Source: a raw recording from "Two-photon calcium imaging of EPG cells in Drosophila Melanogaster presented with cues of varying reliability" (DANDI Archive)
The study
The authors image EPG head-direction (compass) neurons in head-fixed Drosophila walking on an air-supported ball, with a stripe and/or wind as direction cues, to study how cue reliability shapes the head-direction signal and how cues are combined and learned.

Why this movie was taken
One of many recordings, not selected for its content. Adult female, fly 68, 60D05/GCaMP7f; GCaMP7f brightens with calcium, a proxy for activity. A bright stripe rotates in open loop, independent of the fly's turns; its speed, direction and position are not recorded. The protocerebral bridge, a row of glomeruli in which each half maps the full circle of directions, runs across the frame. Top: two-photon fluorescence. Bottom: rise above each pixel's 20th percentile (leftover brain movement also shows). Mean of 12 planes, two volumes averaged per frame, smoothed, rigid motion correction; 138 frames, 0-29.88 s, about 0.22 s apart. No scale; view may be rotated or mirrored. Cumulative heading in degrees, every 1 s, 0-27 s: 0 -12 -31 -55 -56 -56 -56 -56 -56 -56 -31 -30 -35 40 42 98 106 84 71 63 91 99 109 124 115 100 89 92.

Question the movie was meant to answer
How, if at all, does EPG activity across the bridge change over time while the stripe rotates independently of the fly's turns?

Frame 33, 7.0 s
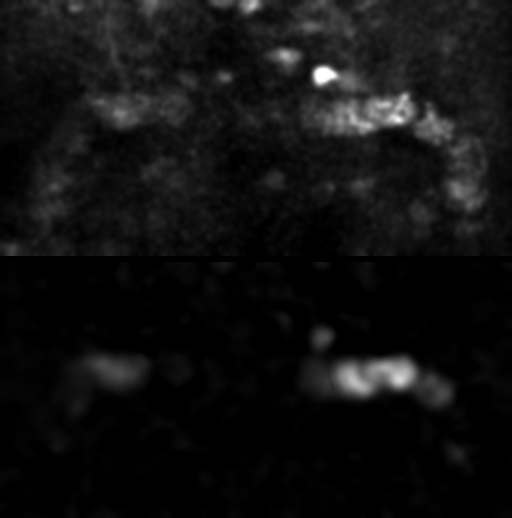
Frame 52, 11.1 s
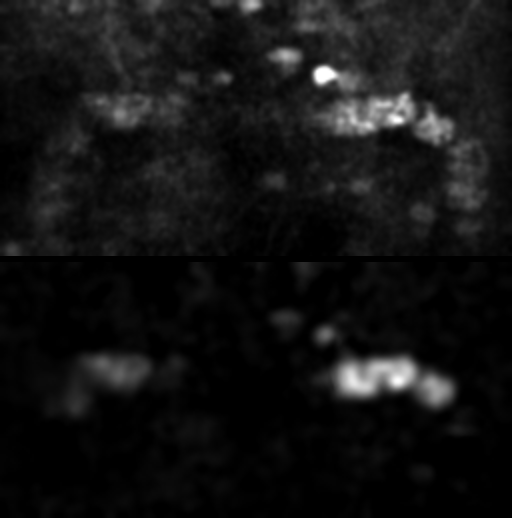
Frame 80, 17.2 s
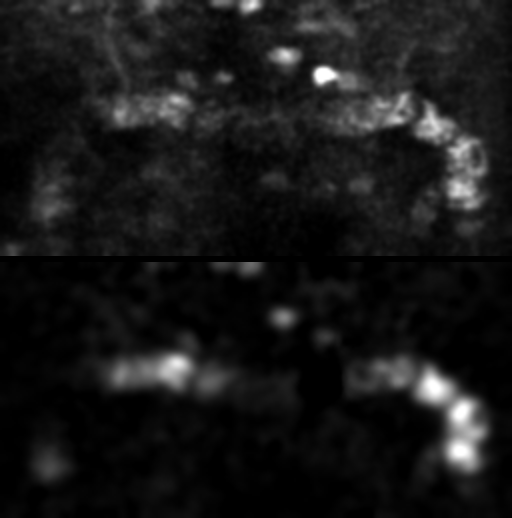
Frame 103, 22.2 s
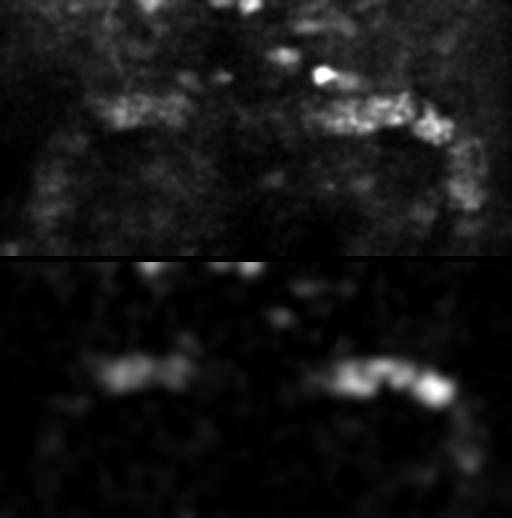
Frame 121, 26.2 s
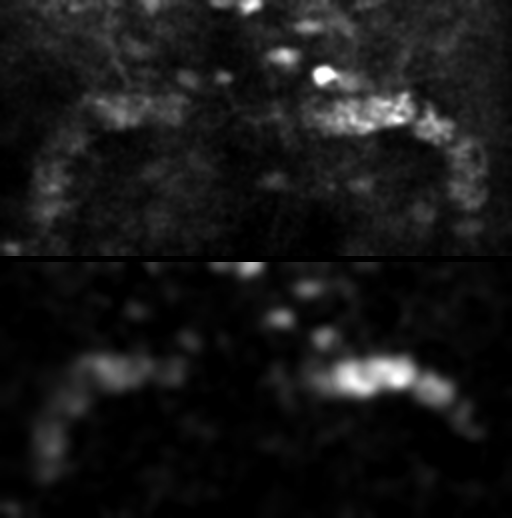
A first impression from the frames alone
Same ring site at the same beat phase, whether the bump arrives backward or forward. The kymograph through the stronger half's middle brightens near 1.6, 3.3, 5.3, 7.2, 9.2, 11.1, 12.9, 14.9, 16.7, 22.5, 24.4, 26.3 and 28.2 s, with faint flashes near 18.5 and 20.5 s. That is one timetable of about 1.9 s with no obvious phase reset, despite the sector change at 12-13 s and a net turn of about 130°. The medial/wrap site is likewise occupied near 2.2, 4.1, 6.1, 8.0, 10.0 and 11.9 s by slipping back, and near 21.4-22.0, 23.1-23.8 and 28.8-29.4 s by moving forward through the lateral tip. Inference: the external drive fixes where the bump should be and when, with a constant stripe-to-bump offset, while the state of the ring decides which way round it travels. The notes stress the shared period but not this shared phase by site.

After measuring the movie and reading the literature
Compass keeps stripe time even while slipping
When a stripe circles a fly about every 1.9 seconds, most points in its compass light at nearly the same moment of every lap, whether the activity goes all the way round with the stripe or follows it part-way and falls back.

Two things could not be shown. Stripe position is not logged, so a constant stripe-to-bump offset is untested. And in the main movie slips are slightly early (12 degrees, interval 3 to 22), so timing is near-equal, not identical.

A fly's compass neurons carry a patch of activity, the bump, that should point in one direction. Here a bright stripe circles the fly regardless of its turns. The first reader said each place along the bridge lights at the same moment of every lap, whether the bump comes round with the stripe or falls back to meet it.

The timetable is real. All windows share a period of 1.905-1.914 s. Of 20 sites, 15 keep phase; four site groups reach R of 0.97-0.98 over 15 cycles, with no step at the 12-13 s sector change. At other periods coherence falls to 0.06-0.21. Full-turn and slip cycles differ by 16, 11 and 12 degrees in three of three testable movies from two flies (23 turn, 21 slip cycles), no more than shuffled labels give. The main movie alone could miss a 20 degree shift; the other two would catch it. A third fly has a 5.70 s lap but too few cycles; fly 66 locks at only 4 of 20 sites; the closed-loop wind movie has no such rhythm.

The interpretation needs trimming. The stripe fixes when a site lights if the bump gets there, not where the bump is at every moment: offset coherence is 0.53, and between 17 and 21 s the bump stays mostly in one sector. Some returns cross over 90 degrees in one frame, so their direction is unresolved.

The likely account, inferred, is a stripe-anchored pull competing with something that holds the bump in a sector. A simple phase-pull model would make slips 18-60 degrees late; all three intervals exclude that. A plain sum of a fixed and a rotating input does better on timing, but the fixed part is larger in only 9 of 21 slip cycles, and in 0 of 23 turns. That the clock is the stripe is also inferred: laps of 1.91 and 5.70 s are each about 5% short of the nominal speeds in Methods.

Averaging two volumes blurs 41 degrees of a lap and may hide jumps, but would not create the rhythm. Nearest is the source paper: Methods assign this stimulus to Extended Data Fig. 7 (bottom), which I could not see. Left as new is the slip/turn comparison by site. Stripe-locked bumps that slide or jump are known from models. The test: logged stripe position, offset in slip and turn laps.

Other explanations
1. Purely phase-based pull (d phase/dt = K sin(stripe - bump)). Toy run: 90 deg lag when unlocked, 72 to 30 deg when locked at K/w 1.05-2, so slips should be 18-60 deg late, and large excursions should come with net drift. Observed slip-turn: CI -22..-3, -17..16, -22..2 deg; main early winding -0.33 turns in 6.4 laps. Survives only very near threshold; 0.1.
2. Linear vector sum of fixed and rotating inputs. Predicts zero net winding and no phase change. For: static exceeds forward in 0 of 23 turn cycles. Against: in only 9 of 21 slip cycles (5/13, 4/6, 0/2), and a backward part of 0.05-0.09 remains. As an exact account 0.3; a nonlinear version is the best explanation.
3. Internal oscillation unrelated to the stripe. Same 1.9 s in two flies, 5.7 s in a third, none in the wind movie; 15982108's growing phase error is a point for it. 0.05.
4. Self-motion drives the shuttle. Recorded heading is flat at 4-9 s while it continues; 0.02. A part in the 12-13 s sector change is possible (timing only).
5. Movement, bleaching or display. Opposite ends alternate and matching sites in the two halves go together (99 and 93 deg); 0.02.
6. Consequence of folding a two-pole shuttle on its own period. Explains the two clusters, not the shared phase in full-turn cycles, where phase follows ring angle (R 0.94-0.95; slips 0.80-0.89); part of the truth, 0.25 as a sizeable contributor.

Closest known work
PMC12321575 (opened in passages), the nearest: same dataset, cells and stimulus; offset constancy is its central measure. Left as new: the comparison of site phase between laps completed and laps missed; no such comparison was found in the passages read.
PMC5306390 (opened in passages): bridge model in which the bump slides with slow and jumps with fast stimulus motion and follows a rotating bar. Same kind of ring dynamics; simulation only, no slip/turn phase comparison in the passages read.
PMC11365315 (opened in passages): ring model with averaging at small cue conflict and winner-take-all at large conflict; not data, no slips of a rotating stripe.
PMC12724720 (opened in passages): plasticity of visual input to compass neurons; the search words returned closed-loop stripes only.
PMC3866453 and PMC4699100 (abstracts only): cue averaging in rodent head-direction models; attractor tracking of moving inputs.
Seelig and Jayaraman 2015 and Kim et al. 2017 are recalled as prior work on stripe tracking and jump/flow; not found or opened here, leads only.

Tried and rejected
First automatic ring decoding collapsed for two movies (flies 64 and 30); replaced by an anatomical map with bridge repeat distance from half-to-half correlation (81 samples, r 0.87-0.88). Internal rhythm, self-motion and brain movement rejected as main causes. Phase-only pull rejected by toy simulation unless near threshold. 'Position is fixed by the drive at every moment' rejected. 'Exactly the same phase' rejected in the main movie: CI -22 to -3 deg. Pure linear vector sum weakened: 9 of 21 slip cycles. 'All slips travel backward' dropped: several steps exceed 90 deg per frame. Population-vector strength dips in fast motion both ways (0.40 backward, 0.53 forward, 0.68 slow), so jump and slide were not separated. Turn/slip sites were preselected as coherent (R>0.8; 15, 17 and 20 of 20), which favours agreement. Processing: each clip is the whole recording (276 of 276 volumes), so no excerpt choice within it. Averaging two volumes and 12 planes blurs 0.22 s (41 deg of a lap) and can hide a brief pass or two bumps, but cannot make a 1.9 s rhythm seen in one movie type and not in wind. Searches found no direct match.

